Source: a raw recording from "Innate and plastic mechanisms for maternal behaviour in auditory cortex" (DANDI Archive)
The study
Mouse pups away from the nest emit ultrasonic distress calls, and virgin females can learn to retrieve them while co-housed with a mother and litter. The authors imaged calcium in excitatory or inhibitory auditory cortex neurons of female mice during tones, pup calls and altered calls, to ask how much call sensitivity is innate and how experience and oxytocin shape it.

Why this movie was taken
It is one of many recordings in the collection, not chosen for its content. It shows the left auditory cortex in vivo of mouse EV42 (C57BL/6), a pup-experienced, co-housed virgin. Excitatory neurons carry a calcium indicator (type not recorded); a cell brightens as calcium rises with firing. Pitch-shifted versions of a pup call were played; the session name suggests call j1a shifted by 3, 6 and 12 semitones. Sound times are not stored, so brightening cannot be tied to a sound. One grey panel, 230 frames about 0.26 s apart, 0 to 58.62 s, from raw frames 180-413 of 980. A 5-frame running mean (1.3 s) and slight smoothing blur fast events; flickering grain is photon noise. Contrast is fixed; motion and bleaching are uncorrected. Scale not recorded; the picture may be rotated or mirrored.

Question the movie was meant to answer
Do excitatory neurons in an experienced female's auditory cortex change in calcium while pitch-shifted pup calls are played, and if so which cells and when?

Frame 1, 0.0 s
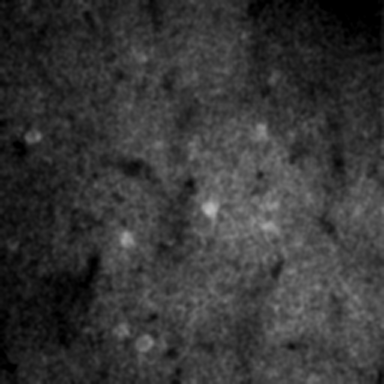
Excitatory neurons of the auditory cortex sit here in a dense felt of their own dendrites and axons, the neuropil, which gives the diffuse, finely fibrous glow between cell bodies. Blood vessels carry no indicator, so they probably account for the dark gaps and streaks. When sound-driven input from thalamus and neighbouring cortex makes a neuron spike, voltage-gated channels admit calcium, the indicator brightens, and pumps then clear the calcium over roughly a second. In other auditory cortex recordings only a small share of excitatory cells answer any one sound, partly because local inhibition holds the rest down. The experiment asks whether cells in this pup-experienced female respond when a pup call is shifted in pitch, which would suggest tuning broad enough to recognise varied calls.

At the start the network looks mostly quiet or dim, with only about eight cell bodies standing out from the neuropil. Two are rings, the form expected when indicator fills the cytoplasm but not the nucleus. The brightest cell, near the centre, looks filled and sends out a short process, probably a dendrite. It may be firing, but strong expression, a filled nucleus or poor health would look the same; only change over time can separate these.

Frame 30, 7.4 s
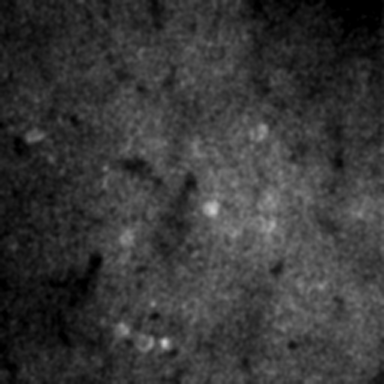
One excitatory neuron left of the central cell, the left ring cell, fires strongly early in this interval. Its soma is already bright at 1.3 s, stays saturated until about 2.8 s, falls by 4.1 s, recovers a little at 4.6–5.1 s and is back near its resting level by 6.1 s. A single spike's calcium would probably clear sooner, and clearance alone cannot give the second rise, so a burst with later spikes seems likely. The lower-left cell joins in more weakly, its soma peaking near 2.3 s, and the top cell shows a faint ring at about 2 s. Most other neighbours stay quiet, as expected of sparse cortical firing, though sound or spontaneous activity could drive it.

Thin processes act too. A long strand beside the upper-right cell glows at 1.3–2.6 s; short segments flash at 4.9 s, and a cluster of points surrounds the far-left ring cell at 6.1 s. These are probably dendrites or axons of neurons largely outside this plane, each crossing it at several places. A compact spot beside the lower ring cell, perhaps a small slice of soma or a thick dendrite, begins to brighten at 6.1 s and is stronger at 7.4 s.

The central cell stays steady, which favours strong expression or a filled nucleus over firing.

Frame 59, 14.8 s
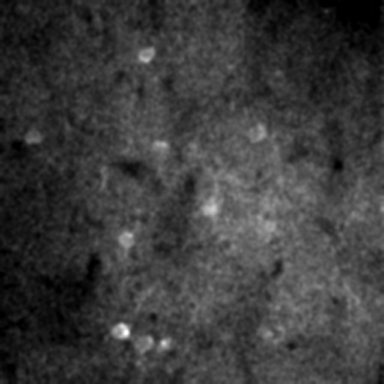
Different excitatory neurons now fire in turn, each in its own brief episode. A cell near the top, indistinct at 8.7 s, lights as a ring at 10.0 s, is lost in the neuropil from 11.3 to 13.6 s, and returns at 14.8 s. Such repeated recruitment could reflect tuning to a recurring sound, but spontaneous firing would look the same. Just above the dark vessel-like gap left of centre, another neuron flares at 12.3 s and drops to a faint shoulder by 13.8 s, suggesting a short burst. The lower-left cell brightens only at 14.8 s.

Around 10.0 s the top cell, a soma well to the right of the lower ring cell, several short process segments and a long thin strand on the right are active together, perhaps through shared input. The compact spot by the lower ring cell stays bright from 8.7 to 12.3 s, with two peaks near 9.5 and 12.3 s, then dims, so its neuron probably fired repeatedly. The central cell's steadiness argues against a large focus shift causing these changes.

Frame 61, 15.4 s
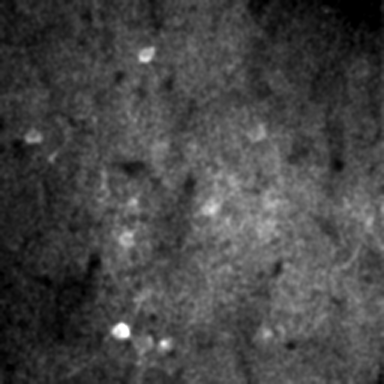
Several excitatory neurons are now active together as the whole neuropil begins to brighten. Within about half a second the felt of dendrites and axons climbs from near its resting level to some 16% above it across the field, which suggests input or local firing spread over many cells rather than a few. The lower-left cell leads among the somata, going from a bright ring at 14.8 s to a solid, display-saturated disc at 15.4 s, so calcium is still entering faster than it is cleared, probably during a burst. The lost dim centre need not mean indicator in the nucleus, because glow from cytoplasm above and below, plus saturation, would hide it. The top cell and the far-left cell brighten more modestly, and the compact spot by the lower ring cell is strong again. Meanwhile the cell just above and right of the vessel-like gap fades into the neuropil.

Processes join in: a short segment lights near the far-left cell, a small spot above the left ring cell, and a curved strand on the right. This overlap could mean shared input, perhaps a call, but the 1.3 s averaging hides who fired first, and coincident spontaneous activity remains possible.

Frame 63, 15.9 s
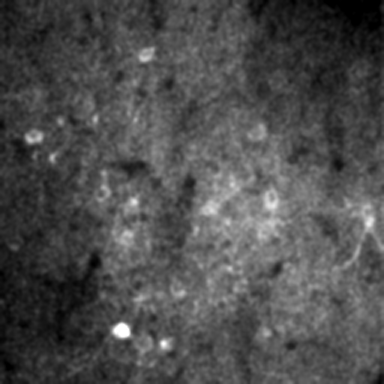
The network is swept by a field-wide rise in calcium. The neuropil is now about 26% brighter than at rest, in every part of the field, so many dendrites and axons are probably active at once. A gain change or stray light would not fit, because the central cell gains less than its surroundings do and the darkest regions gain little.

A second group of excitatory neurons joins the lower-left cell, which stays saturated. Near the right edge a neuron brightens together with several branching processes, and the curved strand noted earlier proves to be one of them, probably a dendrite. Calcium rising in soma and branches together suggests spikes travelling back into the dendrites and opening calcium channels there, though synaptic input could add to it. A cell right of the central one sharpens into a clear ring, the far-left cell strengthens, and a small ring with a short process emerges below the vessel-like gap.

Such breadth favours shared input, possibly a call, or a change in arousal; spontaneous network activity would look similar. The central and left ring cells stand out less mainly because the neuropil around them has brightened. The gradual climb partly reflects averaging.

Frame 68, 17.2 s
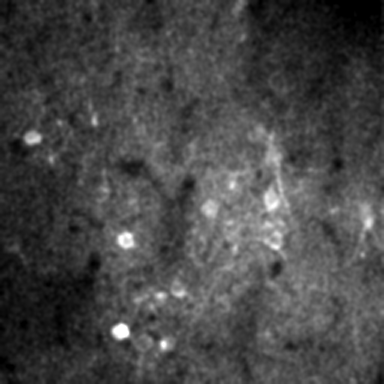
Activity passes from one set of excitatory neurons to another as the field-wide surge subsides. The neuropil peaks near 16.1 s, about 29% above rest, and has lost almost half of that by 17.2 s. The top cell fades into it by about 16.6 s, and the right-edge neuron and its branches dim steadily, so pumps and exchangers are probably clearing calcium after a burst. Meanwhile, the left ring cell is faint until 16.6 s, then becomes a strong ring by 17.2 s, a fresh burst that comes while the neuropil is already falling. The ring cell right of the central one brightens by 16.4 s and stays high. Beside it, a long process emerges from 16.9 s, probably a dendrite, and a small ring-shaped profile appears just below.

The lower-left cell's saturated area roughly halves by 16.4 s and then grows past its first peak by 17.2 s, so calcium has entered again, probably in a second burst. This staggered turnover suggests differing response delays or network relay, though a call is unproven. The central cell loses its process as its soma rounds up, so slight focus drift may contribute to some changes; the stable dark gaps argue against a large shift.

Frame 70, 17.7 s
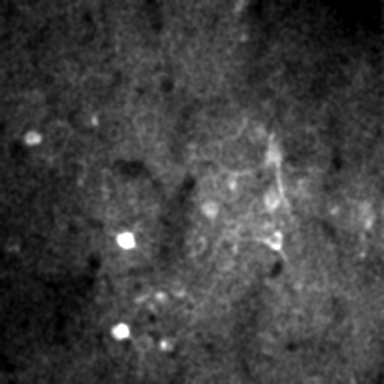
The burst in the left ring cell strengthens, and a second excitatory neuron to the right of centre joins it. The left cell's soma goes from a ring at 17.2 s to a saturated disc by 17.4 s, and faint stubs, probably the bases of dendrites, show around it at 17.7 s. The lower-left cell took the same course earlier, so calcium is probably still outrunning its removal here too. The small ring-shaped profile noted on the right now looks like a soma, tapering into a thin process toward the centre and another the opposite way. Soma and processes brighten together, which suggests spikes invading the dendrites.

Others decline: the ring cell just above it dims, as do the right-edge neuron with its branches and the small ring below the vessel-like gap, fitting calcium clearance. A fine curved process appears at 17.7 s above the central group, through activity or slight focus drift. The steadier central cell argues against a large shift. Neighbours rising and falling oppositely suggests cell-specific timing, though no call can be assigned.

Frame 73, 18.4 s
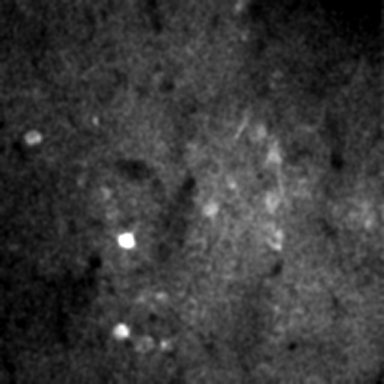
Activity recedes over this interval in most of the excitatory neurons that had joined in, while the left ring cell remains the exception. The neuropil is back at its resting level by about 18.2 s. The right-hand soma loses its process toward the centre by 18.2 s and is a faint partial outline by 18.4 s. The neuron above it dims along with its long process, and so do the compact spot and the short segments above the lower-left cell. The lower-left cell drops out of saturation, so calcium removal is now overtaking entry there after its second burst. The left cell stays saturated, so its firing may continue or its calcium may simply remain high.

Clearance may not explain everything. Several fine profiles fade together, the curved process above the central group is replaced by a straight segment, and the small dark gap below the right-hand soma shrinks, all consistent with a slight focus shift. This weakens the earlier reading of that soma and its processes as spikes invading dendrites. The left and lower-left cells, changing differently, remain the stronger evidence for cell-specific activity.

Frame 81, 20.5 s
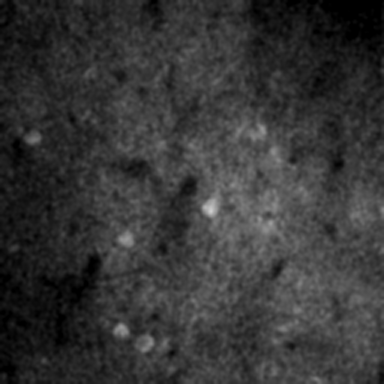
The network falls back to its resting state as calcium clears from the left ring cell, with no new burst evident. That cell is still saturated at 18.7 s, has dropped clearly by 19.2 s and is a faint disc at 20.5 s, a decline of about 2 s that suits pumps and exchangers working after firing has slowed or stopped. Its earlier plateau lasted about as long as the averaging window, so one short burst could explain it. The lower-left cell started to fall earlier but declines more gently, regaining its ring form, perhaps through residual firing or slower clearance. The far-left cell and the compact spot dim too, and the neuropil sits slightly below its level before the surge.

Meanwhile the central cell stands out more and regains its short process, and the lower ring cell sharpens, while the fine profiles on the right dissolve. Falling neuropil glow accounts for much of this contrast. A small focus shift may have helped to reveal and hide some fine profiles, but it would not explain a surge and recovery of the neuropil over the whole field.

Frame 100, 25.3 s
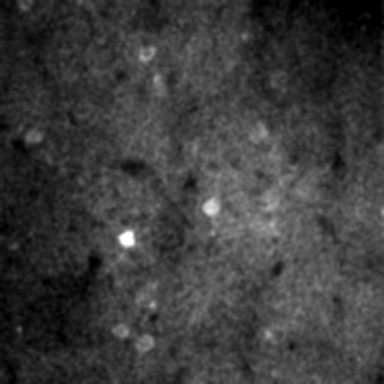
The left ring cell fires again about 8 s after its last strong episode. Its calcium reaches a low near 21.5 s, recovers to a modest ring around 22.5 s, then climbs steeply from 24.1 s to saturation by 25.3 s, probably a few spikes followed by a burst. The lower-left cell, its active companion last time, instead keeps dimming as its calcium clears, so the two are not locked together. The top cell returns as a ring at 25.1 s, now alongside a different partner, suggesting flexible co-activity, whether driven by sound or spontaneous. The soma right of the lower ring cell also starts to show, and the neuropil begins a smaller field-wide rise, about 7% by 25.3 s, so the recruitment is again wider than these cells.

Earlier, a compact spot and a thin straight strand near the top brighten together from 22.0 s and peak near 23.0 s. The strand is gone by 23.8 s while the spot fades more slowly, so they may be separate processes receiving shared input.

By 25.3 s the central cell is round again and brightens by more than its surroundings, its first clear change. That could be modest calcium entry or a slight focus shift, since the nearby vessel-like gap narrows too. Focus hardly explains the left cell's surge, which began earlier.

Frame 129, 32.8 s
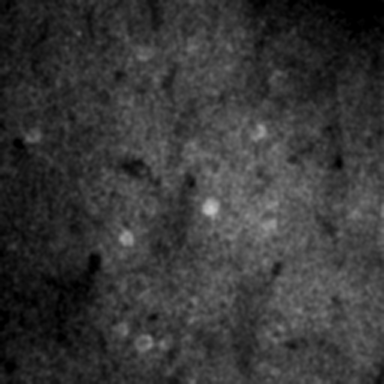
The left ring cell fires in at least one more bout before the sampled network quietens. Its calcium falls from saturation at 25.3 s to a moderate level by 27.9 s, surges close to saturation at 29.2 s, stays raised through 31.5 s and drops to a modest disc by 32.8 s. Clearance alone cannot produce the second rise, and the slow shoulder afterwards suggests further spikes. The top cell peaks near 26.0 s, as does the neuropil, then returns weakly at 28.4 s and again near 31.8 s. Its second return roughly accompanies the left cell's bout and its third comes as that cell declines, so the two overlap loosely rather than as a fixed pair.

Other elements keep their own timing. The soma right of the lower ring cell flashes at about 31 s together with the revived compact spot. Short segments left of the vessel-like gap light at 29.2 s, vanish by 30.2 s and return at 31.5 s, while a straight strand beside the upper-right cell peaks at 30.2 s, with little change in that soma. This strand lies on the opposite side of the soma from the long strand of the opening seconds and matches the straight segment seen at 18.2–18.4 s; it may belong to another neuron.

These repeats could follow successive calls or spontaneous bursts; the steadier central cell argues against focus alone.

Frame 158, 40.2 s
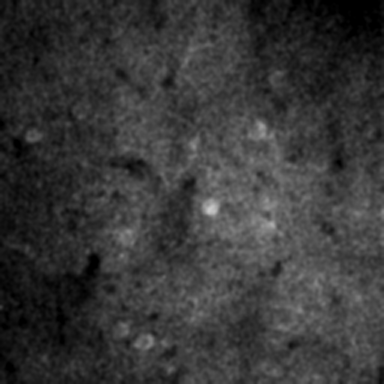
The neuron behind the compact spot beside the lower ring cell fires its strongest episode since about 12 s, while the rest of the sampled network stays mostly quiet. Its calcium surges to saturation by 34.0 s, peaks near 34.6 s, is still high at 35.3 s and has largely cleared by 36.3 s, leaving a faint point that is lost by 38.9 s. That rapid rise and roughly two-second fall suit a burst followed by extrusion. The lower ring cell, touching it, barely changes, so neither focus nor a shared local rise explains the surge.

The left ring cell does not join in. It continues to clear and is nearly lost by 36.3 s, with only a weak, diffuse return by 40.2 s. The soma farther right of the lower ring cell rises modestly near 35.3 s. Short process segments between the lower ring cell and the central cell light at 35.3–36.3 s, after the spot's peak, and probably belong to other neurons. The neuropil stays close to rest throughout, so this is firing by a few cells and not a network-wide event.

At 40.2 s a curved process near the top and fine strands around the upper-right cell appear together as the vessel-like gap changes shape, so slight focus drift is as likely as activity.

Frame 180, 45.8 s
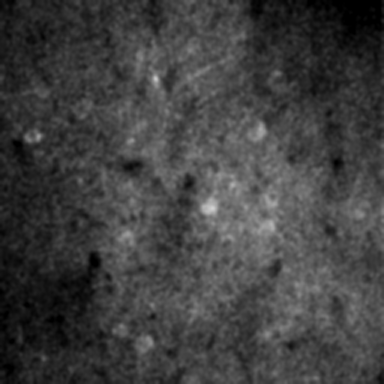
Excitatory neurons fire in brief, staggered episodes. The lower-left cell and the compact spot beside the lower ring cell brighten together at 41.2 s and are dimmer by 42.0 s, just as the left ring cell reaches a bright, filled disc. The soma farther right of the lower ring cell rises weakly with it. The left cell peaks near 42.5 s, is still raised at 43.0 s and near baseline by 44.0 s, so a short burst followed by calcium extrusion would suffice. The central and lower ring cells change little meanwhile, which argues against focus alone. The left cell's lag could reflect different response delays, relay through the network or unrelated spontaneous firing.

Process segments above the vessel-like gaps light at 43.0 s and have faded by 44.0 s, probably dendrites or axons of other neurons.

From about 45 s the neuropil starts to brighten across the field, reaching roughly 12% above rest by 45.8 s. A compact spot and long straight strand appear near the top in the places that lit around 23 s, and the far-left cell strengthens. The neighbouring gap shrinks and the lower ring cell loses its dark centre, partly because the glow around and above them has risen, though a slight focus shift may add to it.

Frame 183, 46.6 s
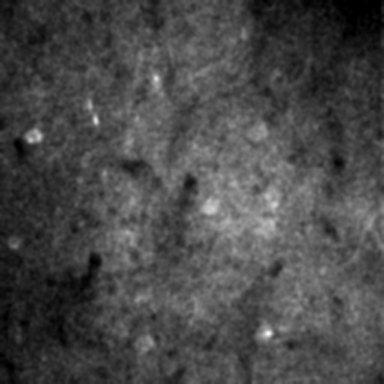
The whole network surges again, and several excitatory neurons and processes rise with it. The neuropil goes from about 12% to 22% above rest within 0.8 s across the field, 30.7 s after the similar point of the earlier surge. The strongest soma lies right of the lower ring cell, next to a small dark gap. It is barely distinct at 45.8 s, visible by 46.1 s and nearly saturated on one side by 46.6 s, so calcium is probably entering during a burst. The far-left cell gains steadily, and two aligned process segments between it and the top spot go from faint to bright, probably one dendrite or axon crossing the plane. Because the 1.3 s average turns a sudden onset into a ramp, these rises may have been nearly simultaneous, which fits shared input, perhaps a call, or a spontaneous event.

The right-edge neuron's branches reappear more faintly, much as they did around 15.9 s. Their return with the neuropil suggests the same input or network state recurring. The upper-right and central cells lose contrast mainly because the neuropil around them has brightened. The elongated vessel-like gaps and the fading straight strand leave room for a small focus change, but that would not lift the neuropil everywhere.

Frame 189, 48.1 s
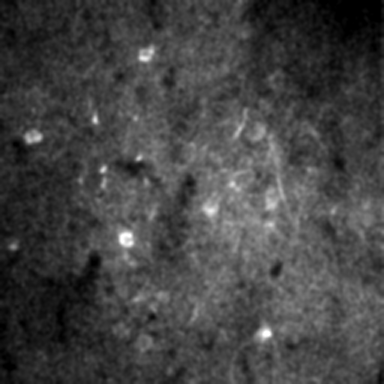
The left ring cell and the top cell begin firing together as the field-wide surge subsides. The neuropil peaks near 46.8 s, about 24% above rest, and is down to about 14% by 48.1 s. The top cell emerges from it as a faint ring at 47.6 s, and the left cell follows at 47.9 s. By 48.1 s both are bright and the left one is nearly saturated, so calcium is probably entering during bursts. The one-frame lag is too short, given the averaging, to establish which fired first. The left cell also lit about a second after the neuropil peak in the earlier surge, so the order is partly repeated. The top cell is not: it led then and comes late now. Shared input, a recurring call or a spontaneous event, could therefore recruit them without fixing the order.

Meanwhile the soma right of the lower ring cell stays bright, whereas the two aligned segments fade after about 47.4 s.

From 47.6 s, strands beside the upper-right cell and points around the vessel-like gap appear as the central cell regains its process and the right-edge branches fade. The same long strand followed the earlier surge, so it may be active with the left cell; a small focus shift could also reveal it, but hardly explains the left cell's steep surge.

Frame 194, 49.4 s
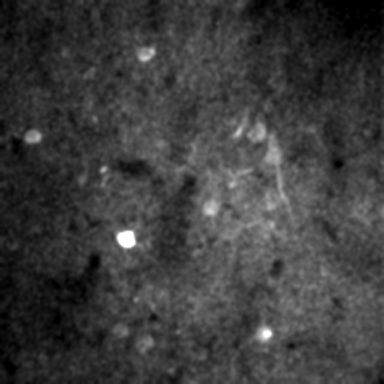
The left ring cell's burst drives its calcium to a sustained high while its partner falls away. Its soma becomes a saturated disc by 48.4 s and stays so through 49.4 s. Because that plateau is shorter than the averaging window, one brief burst could suffice, and continued firing cannot be excluded. The top cell instead dims gradually, so the pair began together but decay apart, probably because the left cell fired more strongly or for longer. The soma right of the lower ring cell remains bright.

Short segments left of the vessel-like gap fade steadily, consistent with calcium clearance. Below the upper-right cell, a triangular soma tapering into a long process emerges over the second, the form of a pyramidal neuron with a dendrite. It may be active, but the central cell rounds up, a branching process appears below it and the small dark gap on the right softens. Slight focus drift is therefore at least as likely there, but would not explain the left cell's abrupt rise.

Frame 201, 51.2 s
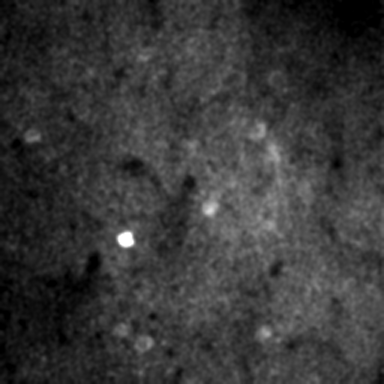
Calcium falls in most of the recently active excitatory neurons, while the left ring cell stays high. The soma right of the lower ring cell is bright until about 50.2 s, then drops to a modest disc by 51.2 s. The top cell fades almost into the neuropil, itself back at rest, and the far-left cell weakens to a faint ring, as expected when firing slows and pumps and exchangers catch up.

The left cell's saturation has now lasted nearly 3 s, well beyond the averaging window, so the earlier suggestion that one brief burst could suffice is weaker. Its saturated area has nevertheless shrunk by about a third since 49.1 s, so removal is beginning to gain on entry. Continued but slower spiking, or a very large calcium load clearing slowly, would both fit.

The fine processes near the upper-right cell and the triangular soma's long process fade together, most clearly after 50.2 s. The triangular soma dims over roughly the same time as the other active cells, which suits calcium clearance. The small dark gap on the right sharpens meanwhile, so a slight focus shift may add to the losses and whether that cell had been firing stays open.

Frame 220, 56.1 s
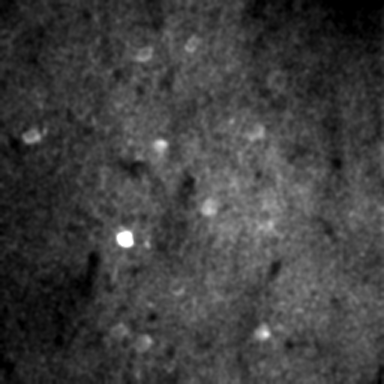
The left ring cell has almost certainly fired again, while a neuron just above the left-hand vessel-like gap starts its own episode. The left cell keeps a saturated core in every frame, nearly 8 s after reaching that level, but its saturated area shrinks to about half by 52–53 s and grows back by 55.3 s. Clearance of one calcium load cannot produce that regrowth, so fresh spikes are the likelier cause.

The other neuron, probably the one that flared near 12.3 s, is indistinct at 52.0 s, bright by 52.7 s, strongest at 54.5–55.3 s and reduced by 56.1 s, fitting a burst or several closely spaced ones. A small spot beside it peaks with it, perhaps its own dendrite. Segments left of the gap light from 52.7 s, and the soma right of the lower ring cell recovers from its dip, so input may be shared, from a call or spontaneous activity.

At 56.1 s these processes vanish as two rings appear near the top and the far-left cell sharpens. One ring is the top cell again; the other had not stood out before. The neuropil is rising too, so a new group is probably being recruited. The gaps elongate, so slight focus drift may contribute.

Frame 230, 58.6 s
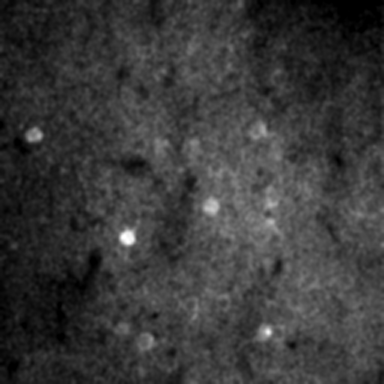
Calcium finally falls in the left ring cell, after roughly 9 s of saturation, so its firing has probably slowed. Its disc shrinks by 57.3 s and drops out of saturation by 57.9–58.1 s, then brightens again at 58.6 s. Clearance alone cannot give that rebound, so a few fresh spikes are likely, although a small focus shift could add to it. The neuron above the left-hand vessel-like gap is nearly lost by 57.3 s, fitting extrusion after its burst. The soma right of the lower ring cell dips at about the same time but recovers by 58.1 s.

Other neurons go through a short shared episode. The neuropil peaks near 56.8 s, about 13% above rest and 30.7 s after its smaller peak at 26.1 s. The top cell and its neighbour peak with it and fade by 57.9 s, and the far-left cell reaches its brightest level at 57.3 s. A small profile below the central cell comes and goes between 56.6 and 57.3 s, through activity or slight focus drift.

Over the recording, a few excitatory neurons fired in repeated, loosely overlapping episodes, the left ring cell most strongly. The neuropil's rises came back after 30.7 s in the same order, large then moderate, which hints at a repeating external schedule such as the sounds. Without sound times, this cannot show tuning to a particular pitch shift.

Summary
Excitatory neurons in auditory cortex integrate input from thalamus and neighbouring cortex. When they spike, calcium enters through voltage-gated channels, the indicator brightens, and pumps and exchangers then remove the calcium. Here two kinds of activity appeared. First, the neuropil, the felt of dendrites and axons, brightened across the whole field near 16.1 s (about 29% above rest), 26.1 s (9%), 46.8 s (24%) and 56.8 s (13%), each time with several somata. Second, a few neurons fired in staggered episodes of their own while most stayed dim. The left ring cell was most active, with episodes at 1.3–2.8 s, 17.4–18.7 s, 25.3 s, 29.2 s and 42.5 s, then a saturated plateau from 48.4 to about 57.5 s, probably repeated spiking. The lower-left cell was saturated around 15.4–18 s, in two bursts. The spot beside the lower ring cell was strongest at 9–12.5 s and fired again at 34.6 s; the soma to that cell's right rose strongly at 46.6 s. The top cell appeared near 10, 15.4, 26, 28.4, 31.8, 48.6 and 56.8 s. Small focus shifts may have revealed some fine processes, but not the field-wide rises. The central cell stayed comparatively steady, apart from a modest rise near 25.6 s, so its brightness probably reflects strong expression or a filled nucleus.

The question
The movie answers it partly. Calcium clearly changes in particular excitatory neurons and in the neuropil. Comparing 14.3 s with 16.1 s shows the neuropil, the lower-left cell and the right-edge neuron rising; at 17.7 s the left ring cell has joined. The neuropil surge, the right-edge branches, the long strand and the left ring cell's late rise return about 31 s later. The neuropil trace repeats closely at a lag of 30.7 s. Three pitch-shift recordings from different mice, this one included, have neuropil peaks at the same point of a 10.2 s cycle counted from the start of recording, so a scheduled event, most simply the sounds, probably drives the field-wide rises. In this movie the steps of that cycle differ: one gives a large rise, the next a moderate one and the third (near 5 and 36 s) almost none. A repeating set of three sounds of unequal effect would explain this, but each large or moderate step is seen only twice, and no sound record says which shift was played. The left ring cell, the compact spot and the neuron above the gap also fire off this schedule, so spontaneous firing remains likely for them.

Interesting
1. The field-wide rises recur after 30.7 s, unequally within the cycle. Broad sound-driven input preferring one version of the call is a good explanation. Sounds also trigger small body movements in mice (PMC13326863), which could contribute through arousal. Confidence that the rises are timed from outside is moderate to high; that they show pitch preference, low. Recorded sound times, pupil and whisker tracking, and many repeats with silent trials would separate these.

2. The left ring cell kept a saturated core for about 9 s, and its saturated area shrank by half and regrew within that time, so repeated spiking is likelier than slow removal of one load. Successive sounds or a lasting state change could drive it. Confidence is moderate. Cell-attached recording with imaging below saturation would test it.

3. The long strand below the upper-right cell lit with the left ring cell near 2, 17 and 48 s, but not in that cell's episodes at 25, 29 and 42 s. The two later events began about a second after the neuropil peak, which suggests a delayed group, perhaps recruited by network relay; the one near 2 s fits no strong neuropil rise. Chance or brain movement could also link them. Confidence is low. Multi-plane imaging with an activity-independent second label and shuffled controls would test it.

